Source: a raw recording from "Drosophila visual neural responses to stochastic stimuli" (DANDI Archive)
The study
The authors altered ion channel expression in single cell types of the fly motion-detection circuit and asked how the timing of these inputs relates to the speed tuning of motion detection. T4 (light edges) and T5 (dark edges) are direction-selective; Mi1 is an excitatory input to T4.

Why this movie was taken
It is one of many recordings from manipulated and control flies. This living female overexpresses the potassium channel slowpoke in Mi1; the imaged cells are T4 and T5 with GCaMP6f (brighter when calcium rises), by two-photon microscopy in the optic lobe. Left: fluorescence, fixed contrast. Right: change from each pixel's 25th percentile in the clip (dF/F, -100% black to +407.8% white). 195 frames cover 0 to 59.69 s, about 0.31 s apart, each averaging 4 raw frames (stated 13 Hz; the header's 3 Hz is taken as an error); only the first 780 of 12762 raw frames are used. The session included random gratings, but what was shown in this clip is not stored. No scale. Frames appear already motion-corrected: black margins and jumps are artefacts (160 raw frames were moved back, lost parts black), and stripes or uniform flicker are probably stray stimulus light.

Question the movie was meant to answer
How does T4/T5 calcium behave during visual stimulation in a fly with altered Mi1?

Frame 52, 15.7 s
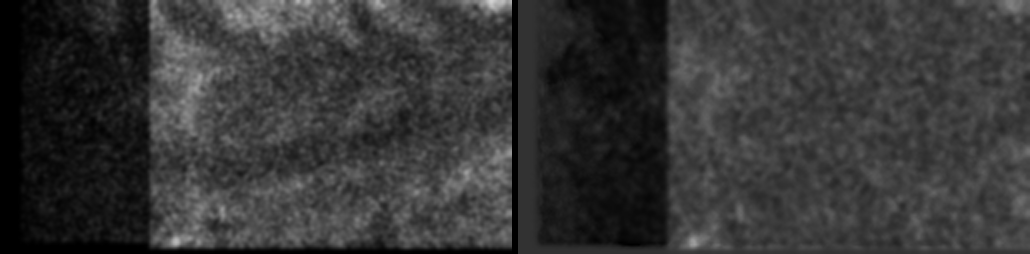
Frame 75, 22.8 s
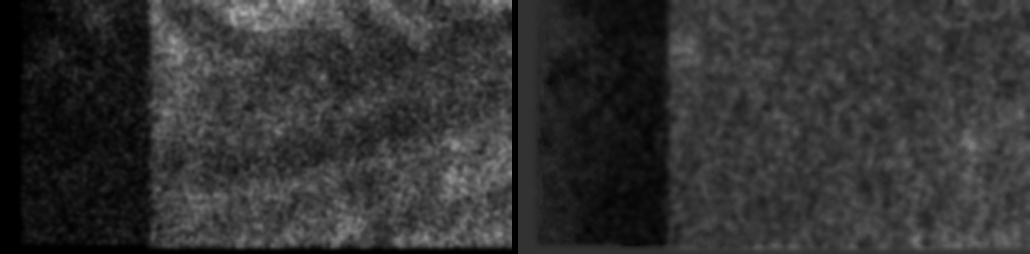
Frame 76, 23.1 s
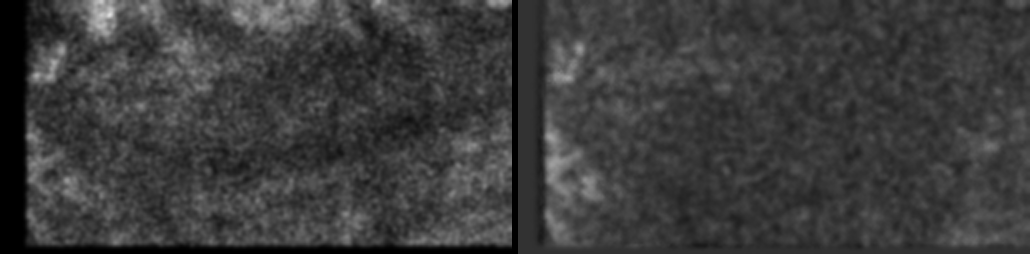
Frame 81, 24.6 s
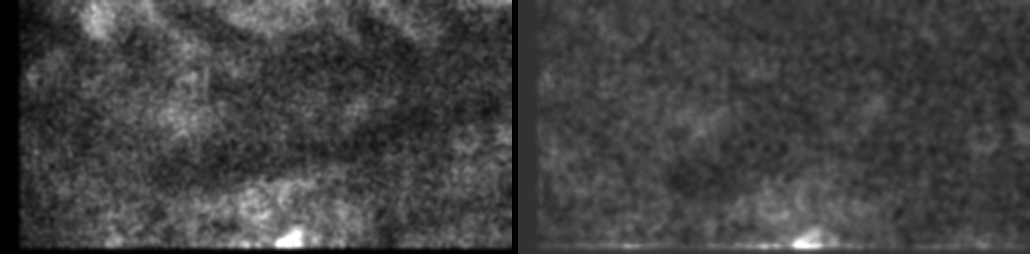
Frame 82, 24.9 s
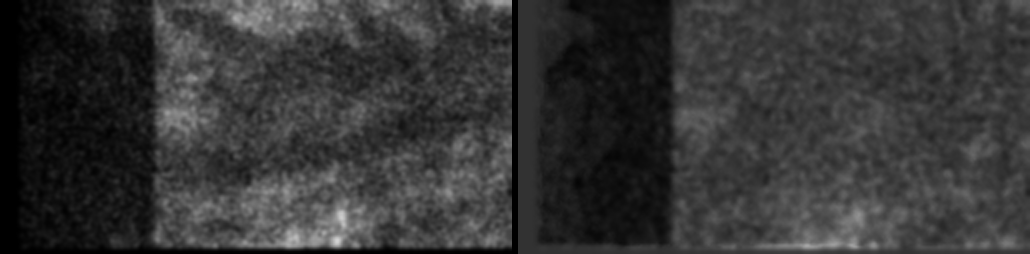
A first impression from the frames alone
Opposite-going sequences may run in different depth tracks of the same band. Seen: the sequences at 11-14 and 23-26 s have their brightest terminals toward the lower edge (11.7, 23.7, 24.6, then the oblique row at 25.5 s). The opposite-going sequences hug the strip border (33.8 s and 45.5-45.8 s). At 24.6 and 45.8 s the landmarks look similarly placed, yet the peaks lie at different depths at about the same position along the band. Known: T4/T5 axons sort into lobula plate layers by preferred direction. Inference: the lower band probably holds two adjacent, oppositely tuned sublayers, which would explain its two-way travel better than one intermixed population. The separation is incomplete: the border tissue also rises modestly at 24.6 s, and the tracks converge toward the far end.

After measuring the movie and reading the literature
Opposite motion waves use neighbouring depth tracks
In one fly's motion-detecting brain region, activity waves running in opposite directions follow two neighbouring depth tracks, and a similar split appears in four of five other flies under the strictest test, as the well-known layering of motion detectors would predict.

What cannot be tested comes first. The clip has no stimulus log, layer marker or scale, so the layers and the direction of the stimulus are inferred. One of five other movies fails the strictest depth test.

T4 and T5 axon terminals are sorted by preferred direction into four lobula plate layers, with opposite directions in adjacent layers. The first reader suggested that one band in this movie holds two such sublayers. For this fly the pixels support that.

Four sequences travel along the band, two left to right and two right to left (position-time r = +0.96, +0.96, -0.99, -0.98). In single peak frames, unregistered, the left-to-right waves lie 30-37 pixels below the dim strip and the right-to-left waves 13-23 pixels, without overlap in 9 of 9 bins across the middle of the band. Projected maps give an offset of 17-20 pixels between directions and at most 2.2 between repeats. Landmarks move by at most 4 pixels. Maps from disjoint pairs correlate at 0.62-0.65, against -0.06 for the same-direction control.

The result is narrower than the whole band. At the left the second left-to-right wave enters the shallow track, and at the right the tracks merge. The image edge truncates the deep track. With fixed image windows the first wave's offset shrinks or reverses, because active tissue above the strip is included.

Maximum projection did not create the split, since single peak frames show it. Averaging four raw frames blurs along the direction of travel; the strip-aligned axis limits its effect on depth, but unaveraged frames were not available. The excerpt gives only two sweeps per direction, so later repeats are untested. Measurements used the fluorescence panel, not the dF/F display.

Comparing depth in the same image columns, 4 of 5 other movies show the split (10 of 12 matched pairs with this one). It is clear in three and weak in one; the Mi1-driver control, whose band is a steep arc, fails, although its map suggests two tracks by eye. Two CT1-driver controls pass, so slowpoke is not needed for the split; a smaller effect of genotype was not tested.

The best explanation is ordinary anatomy: two adjacent, oppositely tuned lobula plate layers swept retinotopically (0.9). The nearest paper opened, PMC8769539, maps layered, retinotopic T4/T5 tuning with the same indicator and moving edges. Only the display of it as paired travelling fronts in this recording remains. The source paper was unavailable.

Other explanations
1. Tissue movement: landmark shifts at most 4 px and mean shift at most 0.4 px against a 17-20 px offset, which is present unregistered. In-plane movement is excluded; a focus change repeated with each direction is not directly tested but unlikely. About 0.02.
2. Edge polarity (T4 v T5) rather than direction sets depth: T4-only and T5-only lines gave identical results by layer, and the tracks also differ in travel direction. Stimulus file missing, so untested here. About 0.04.
3. Chance recruitment from one mixed population: disjoint maps correlate 0.62-0.65 against -0.06. About 0.01.
4. Axon shafts crossing one layer to reach another, out-of-focus light or oblique sectioning: may explain the streaks in frames 147-150 and the overlap; does not explain the mid-band separation. Contributes.
5. Slowpoke in Mi1 as cause: 2 of 3 driver-only controls pass the column test (other4, other6, both CT1-driver). The matched Mi1-driver control (other5) does not pass it, so absence of any genotype effect is not shown; slowpoke is not needed for the split. About 0.03.

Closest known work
Nearest: PMC8769539 (opened at passages). GCaMP6f in T4/T5 lobula plate terminals, ON and OFF edges moving in several directions; direction tuning by layer, retinotopic maps, adjacent layers with opposite tuning. Same: indicator, cells, layered opposite tuning. Differs: logged stimulus and single-terminal analysis there; here an unlogged clip in a Mi1-slowpoke fly. Left as new: only that the layering is visible as paired travelling fronts in this recording.
PMC7069908 (opened at passages), review: four layers, adjacent ones opposite in direction, the same for T4-only and T5-only lines with gratings.
PMC5047565 (opened at passages): GCaMP5 in terminals; each cardinal direction activates its sublayer; gratings.
PMC5737883 (opened at passages): layer-3 T4/T5 line, upward tuned; background.
PMC5582866 and PMC12488493: abstracts only.

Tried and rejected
Tests that could not be run: stimulus direction and polarity (no log), layer identity (no marker), later stimulus repeats and unaveraged frames (only raw frames 1-780 of 12762, averaged by 4, were available).
Tests that came out weak or against: curve-free column test fails in other5 and, with y 50-118, for A1 in the main movie and for A2-B1 in other6 (the printed output was cut before the end of the third window, y 70-118). Pixelwise cross-pair direction-index correlations in the other flies range from -0.02 to 0.55, and the same-direction control is as high as 0.37-0.39 in other5 and other6. Position-time correlations are weak for A2 in other3 (0.04) and other4 (0.02), B1 in other5 (0.17) and A2 in other5 (0.64). A polynomial band fit was poor in the main movie. Image shifts in other2 are larger (mean vertical shift -2.5 px in B1).
Not pursued: weak travelling fronts in the upper band.

